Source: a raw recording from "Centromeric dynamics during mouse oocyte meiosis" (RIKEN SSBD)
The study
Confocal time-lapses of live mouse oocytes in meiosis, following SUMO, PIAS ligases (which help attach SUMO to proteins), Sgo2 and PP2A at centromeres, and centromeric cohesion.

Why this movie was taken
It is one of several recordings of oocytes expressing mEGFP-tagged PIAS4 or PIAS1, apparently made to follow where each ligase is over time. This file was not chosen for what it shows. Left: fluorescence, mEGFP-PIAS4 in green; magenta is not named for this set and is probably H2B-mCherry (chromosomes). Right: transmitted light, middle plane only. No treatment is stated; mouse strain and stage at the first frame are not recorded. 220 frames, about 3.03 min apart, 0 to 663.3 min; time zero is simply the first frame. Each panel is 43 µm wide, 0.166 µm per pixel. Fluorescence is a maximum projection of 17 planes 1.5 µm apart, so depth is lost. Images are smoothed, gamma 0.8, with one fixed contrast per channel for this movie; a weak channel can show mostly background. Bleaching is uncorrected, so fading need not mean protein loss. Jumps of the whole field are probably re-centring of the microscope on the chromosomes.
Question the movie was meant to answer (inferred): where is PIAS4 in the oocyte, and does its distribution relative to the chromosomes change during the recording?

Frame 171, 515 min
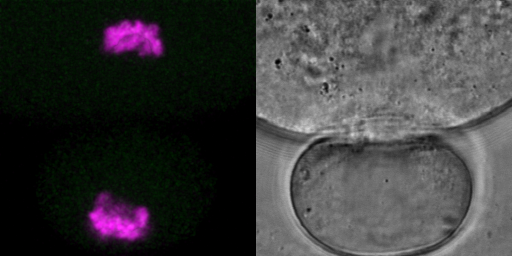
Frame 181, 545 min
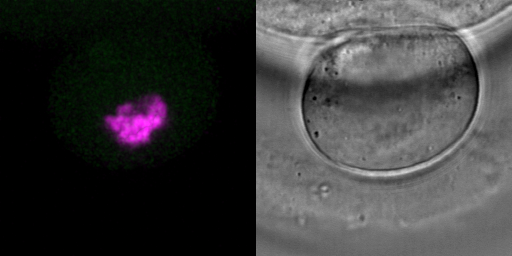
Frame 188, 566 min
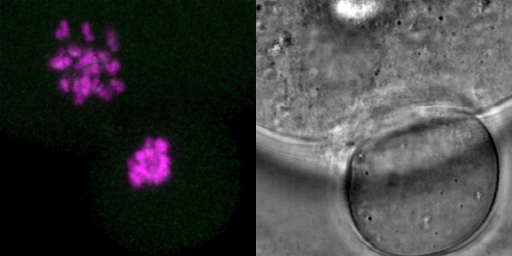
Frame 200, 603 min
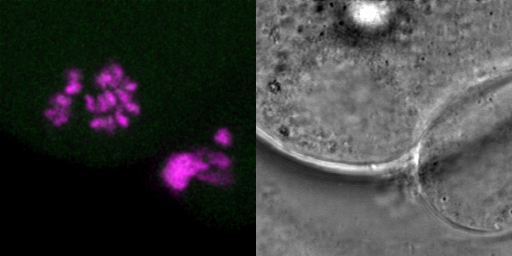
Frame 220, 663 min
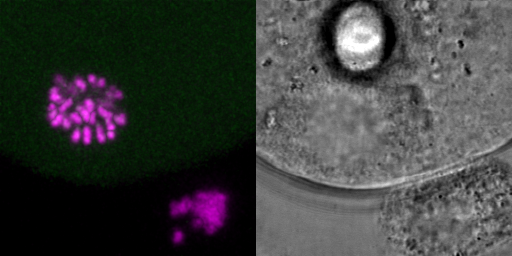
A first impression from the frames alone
A chromatin-free PIAS4 patch at the probable midbody. Seen: the notes record a small PIAS4-channel patch at the cell contact from about 554 min that brightens until about 582 min. At 585-606 min the contact-facing edge of the polar-body chromatin still has a slight PIAS4-channel excess. It has no H2B counterpart at first, so neither spill-over nor chromatin binding explains it. Inference: PIAS4, or material it binds, may accumulate in the midbody, where a SUMO ligase could act on abscission proteins. Autofluorescent or aggregated material is the main alternative.

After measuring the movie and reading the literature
Green spot where egg meets polar body
In one mouse egg, a small spot of the tagged protein PIAS4 appears where the egg touches its newly shed polar body, at first well away from any DNA, but the movie cannot show whether it is the midbody (the leftover bridge of division) or material from a polar body that dies soon afterwards.

What the midbody claim most needs cannot be tested here: a midbody marker, mEGFP alone, single planes and more oocytes. The evidence is one PIAS4 oocyte, because the other two PIAS4 movies never show a polar body.

When a mouse egg sheds its first polar body, the two cells stay joined for a time by a midbody. The first reader saw a PIAS4 patch at this contact and proposed that it marks the midbody. The patch is real; its identity is open.

From 548 to 566 min a faint green spot sits at one corner of the contact. Only three of seven frames exceed every random comparison disc, but the spot recurs at the same corner. H2B there is almost nil, and the chromatin is 4-11 µm away. From 569 to 582 min the spot is unmistakable, though a change of depth may add to the brightening. The reader missed that polar-body chromatin stretches towards it from 569 min and overlaps it by 579 min. The later green excess lies on chromatin and cannot be separated from chromatin-bound PIAS4.

Spill-over is excluded by an accident of the movie. When the polar body lyses, its chromatin stays strongly red but its green falls to about zero, subject to the unknown black level.

Support for a midbody is circumstantial. Transmitted light shows a refractile lens in the middle of the contact, then refractile material at the corner with the spot. A published oocyte study describes the midbody as refractile, with a remnant held between egg and polar body. That chromatin is drawn in by a tether is inference. Against it, no spot stands out in the telophase maps inspected, at a display that shows the later spot.

The equal rival is material from a failing polar body. Granular debris lies beside the spot, the polar body blebs at that time, and it lyses about 75-90 min later. The one PIAS1 movie with a polar body in view has a noisy H2B-free spot beside granular material, and its polar body also ends granular. This post hoc match argues against a PIAS4-specific effect.

Oocyte midbodies contain mRNA and active translation, so a tagged protein could collect there without any ligase role. No paper found places PIAS4 at an oocyte midbody, and the source paper was not located. The decisive test is mEGFP alone against mEGFP-PIAS4 with a tubulin or MKLP1 marker, in oocytes whose polar bodies survive.

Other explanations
1. Aggregate, debris or degenerating material at the edge of a failing polar body (about 35%), including autofluorescence, which has no control here. For: granular material beside the spot, blebbing at 189-193, a granular polar body at 215, green lost at 218. L12 has similar granular material at its spot and a granular polar body at 220. Against: the spot fades before lysis, and the polar body looks even at 183-188.
2. PIAS4 on a piece or pole of polar-body chromatin pulled to the contact (about 15%). For: the tail joins from 189; green on chromatin is probably real, given the lysis control. Against: chromatin is 4-11 µm away and red is 0.9-2.4 at 182-188.
3. Fold or thickness of cytoplasm in the projection, or refocusing (about 10%). For: field jumps at about 179-189; weak early signal. Against: round, 2.6-3.5 times the median cell signal at 189-193, with dimmer surroundings.
4. Red spill-over: effectively excluded.
Remaining 5%: something else.

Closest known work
Nearest: PMC10654508 (opened in passages): mouse oocyte meiotic midbody and remnant, refractile in brightfield, kept between egg and polar body, enriched in RNA, ribosomes and nascent translation. Same place, cell and division; the passages read do not mention PIAS4. Left as new: only a PIAS4-tag signal near that place, in one oocyte. Its translation result offers a non-specific route.
PMC7390632 (opened in passages): SUMOylated KIF4A, adjacent to the midbody, promotes abscission in U2OS cells. SUMO in abscission, but somatic cells and no PIAS4 localisation in the passages read.
PMC4616058 (opened in passages): SENP3 lies between separating chromosomes at anaphase/telophase I in mouse oocytes. A SUMO protease, not a ligase; no remnant.
PMC9194678 (opened in passages): SUMO and PML around oocyte chromosomes; no midbody passage returned.
PMC4652202 (not opened, abstract): Cep55-GFP from injected mRNA concentrates at the oocyte midbody in telophase; different protein.

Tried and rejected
Red spill-over: rejected by the lysed polar body. Noise: rejected for 189-193; not rejected in every single frame of 182-188, where 4 of 7 lie within the null range. PIAS4 replicates: 0 of 2 with a polar body. Fig1B L14 and L7: not testable. L12 frames 173-182: green near the contact (p = 0.017, 0, 0.10, 0.06, 0, 0, 0.12), but it adjoins the bright egg edge, so not counted; L12 201-206: p = 0.003, 0, 0, 0, 0.007, 0.02. Telophase contact: inspected by eye, not measured. One script failed.

